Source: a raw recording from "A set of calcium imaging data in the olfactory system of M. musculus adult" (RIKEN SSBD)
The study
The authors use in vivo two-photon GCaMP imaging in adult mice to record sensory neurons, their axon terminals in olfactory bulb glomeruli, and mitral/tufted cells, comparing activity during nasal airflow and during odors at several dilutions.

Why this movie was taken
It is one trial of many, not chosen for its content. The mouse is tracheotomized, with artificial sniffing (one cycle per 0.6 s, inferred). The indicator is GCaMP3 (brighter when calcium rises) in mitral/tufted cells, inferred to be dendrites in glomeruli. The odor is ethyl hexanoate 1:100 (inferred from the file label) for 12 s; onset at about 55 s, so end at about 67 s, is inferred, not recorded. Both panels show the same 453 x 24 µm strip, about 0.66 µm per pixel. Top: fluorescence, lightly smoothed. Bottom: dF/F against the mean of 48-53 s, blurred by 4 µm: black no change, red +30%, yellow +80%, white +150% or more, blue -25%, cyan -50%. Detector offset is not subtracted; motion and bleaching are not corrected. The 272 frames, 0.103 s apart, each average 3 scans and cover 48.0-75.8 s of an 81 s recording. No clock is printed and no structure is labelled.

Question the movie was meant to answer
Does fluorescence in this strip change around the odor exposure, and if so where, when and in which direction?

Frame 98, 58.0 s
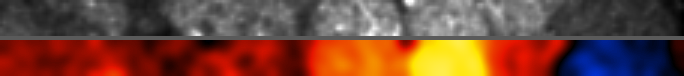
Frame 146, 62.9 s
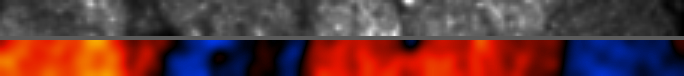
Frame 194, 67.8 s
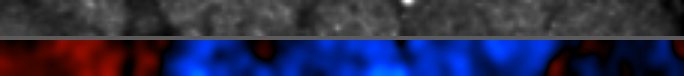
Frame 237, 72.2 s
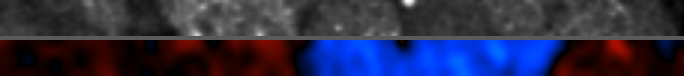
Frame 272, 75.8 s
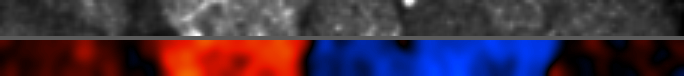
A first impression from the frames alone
Post-odor rebound: sniff responses grow cycle by cycle beyond the pre-odor level. Frames: the rhythm returns from about 70.4 s, the peak is about 20% at 72.6 s, 40% at 73.9 s and 46% at 75.6 s, on a raised trough. The pre-odor swing was only about 11%. The three glomeruli beside it stay low, so this is not a general return of airflow drive. Inference: a retained trace of odor acting on axons released from block, sensitized airflow input, or disinhibition. If residual odor is the cause, a falling concentration would pass back through this glomerulus's effective range, making the rebound a delayed readout of clearance.

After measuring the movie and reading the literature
A smell response returns seconds after odor ends
In one patch of one imaged strip of a mouse's smell center, activity fades about four seconds into a strong fruity odor, stays quiet until about three seconds after the odor seems to end, and then returns sniff by sniff to well above its starting level, in all four trials examined; the cause was not tested.

The tests that would identify the cause could not be run here: no dilution series, no-odor or no-airflow trial, odor sensor or axon recording is in the available files. The one indirect test available gave no support to residual odor: the odor-driven left domain keeps at most 3.5 points of odor-phase rhythm at 70-75.8 s, zero within scatter at another plausible sniff frequency, against 54-58 points during odor.

What is seen is firm. One large domain, probably mitral/tufted dendrites, follows each artificial sniff weakly before odor, responds strongly at about 55 s, and falls below its starting level by about 59-60 s while other domains still follow sniffs. It is nearly silent until about 70 s, some 3 s after the inferred odor end. Its sniff peaks then climb, rising in 34 of 35 successive steps over four trials, to about +65% in the main movie's gray panel, or 46% on the colour scale. The swing is about twice the pre-odor swing in 4 of 4 trials, though only 1.3-1.5 times relative to mean brightness. Growth flattens, and the excerpt ends before any fall.

The rise covers the whole domain with sharp borders; three neighbours stay 22-41% below baseline. Motion, saturation, repeated frames, baseline choice and scan averaging do not produce it. All four trials share one field, so no claim is made about other glomeruli or mice.

Timing narrows the cause. The right domain regains its airflow rhythm at 67.3 s, so airflow had not failed and inhibition shared with that domain had ended. In all four trials the rebound peaks earlier in the sniff than neighbours' recovery would predict, by 16-26 degrees relative to G5, then moves 20-24 degrees later as it grows. This fits release of blocked sensory input as odor falls, but the later shift also fits a return to the airflow response.

I infer release from block or deep adaptation with falling residual odor as the most likely single account (about 40%). Bulb-level rebound or slow disinhibition, and adaptation recovery without odor, together are more likely than it. The first reader's observation therefore stands, while its mechanism cannot be decided.

Rebound of suppressed mitral/tufted glomeruli after odor is known (PMC13066794). What remains here is a delayed, sniff-resolved build-up in one domain. I did not find that in the passages read; the source paper and Lecoq et al. 2009 were not readable.

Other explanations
1. Recovery from sensory adaptation with a transiently enhanced airflow response, no residual odor, about 25%. For: L follows airflow before odor (16-17 points); phase drifts toward the airflow phase; A shows no residual odor rhythm. Against: swing about 2 times pre-odor, phase still earlier than neighbours', no overshoot in airflow-driven G3 and G5.
2. Bulb-level OFF response: slow disinhibition or intrinsic rebound of mitral/tufted cells, about 28%. For: rebound in M/T glomeruli suppressed during odor is published (PMC13066794); L itself was suppressed. Against: 3 s delay and a 5 s build-up while R is released at 67.3 s, which excludes only inhibition shared with R; slow local inhibition is open.
3. Arousal or an unrecorded stimulus or airflow change, about 5%. Against: one domain, same latency in 4 of 4.
4. Motion, bleaching, leakage or display artefact, about 2%. Against: a check shifts, sharp borders, opposite neighbours, 4 of 4, baseline-independent.

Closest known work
Nearest opened: PMC13066794 (passages read). M/T dendrites in awake mouse glomeruli show OFF responses anticorrelated with ON responses and rebound excitation after suppression during odor. Same: activity of suppressed M/T glomeruli after odor. Differs: 5 s odors at one concentration, other odors, no artificial sniffing. What is left here: a silent gap of about 3 s, a build-up resolved sniff by sniff, and a phase drift, in one domain.

PMC4585128 (passages read): 30 s odor lowers later glomerular responses for minutes by reduced sensory input. Same: adaptation. Differs: opposite direction; no overshoot in passages read.
PMC11908152 (passages read): non-monotonic concentration responses in M/T glomeruli. Differs: authors say not rapid adaptation; no post-odor rebound found.
PMC6666444, Lecoq et al. 2009, on peripheral adaptation at high odor concentration: could not be opened; title known from the reference list in a check.
PMC13116878 (passages read): airflow-driven basal activity; no rebound found. PMC8059884 (passages read): glutamate drive, slow return after offset; no delayed overshoot found. PMC5890244 (passages read): first sniff only.

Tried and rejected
Colour decode in checks: faulty below +30%, replaced by a check. Motion, leakage, display and baseline choice as causes. Declining tail of an earlier trial: pre-odor slopes -0.74 to +0.86 %/s have mixed sign and L baselines agree across trials (0.249-0.254). Residual odor rhythm in A: no clear effect. Absolute phase as proof of odor: rejected, too frequency-dependent. Twofold swing as a pure gain change: relative to mean brightness it is only 1.3-1.5 times.

Processing: the strip is one scan line band, not a projection or trial average. Each frame averages 3 scans (0.103 s, about 6 frames per sniff), which can blunt peaks but cannot create a rise over 5 s. The excerpt hides 75.8-81 s and everything before 48 s, so the decay is unseen.

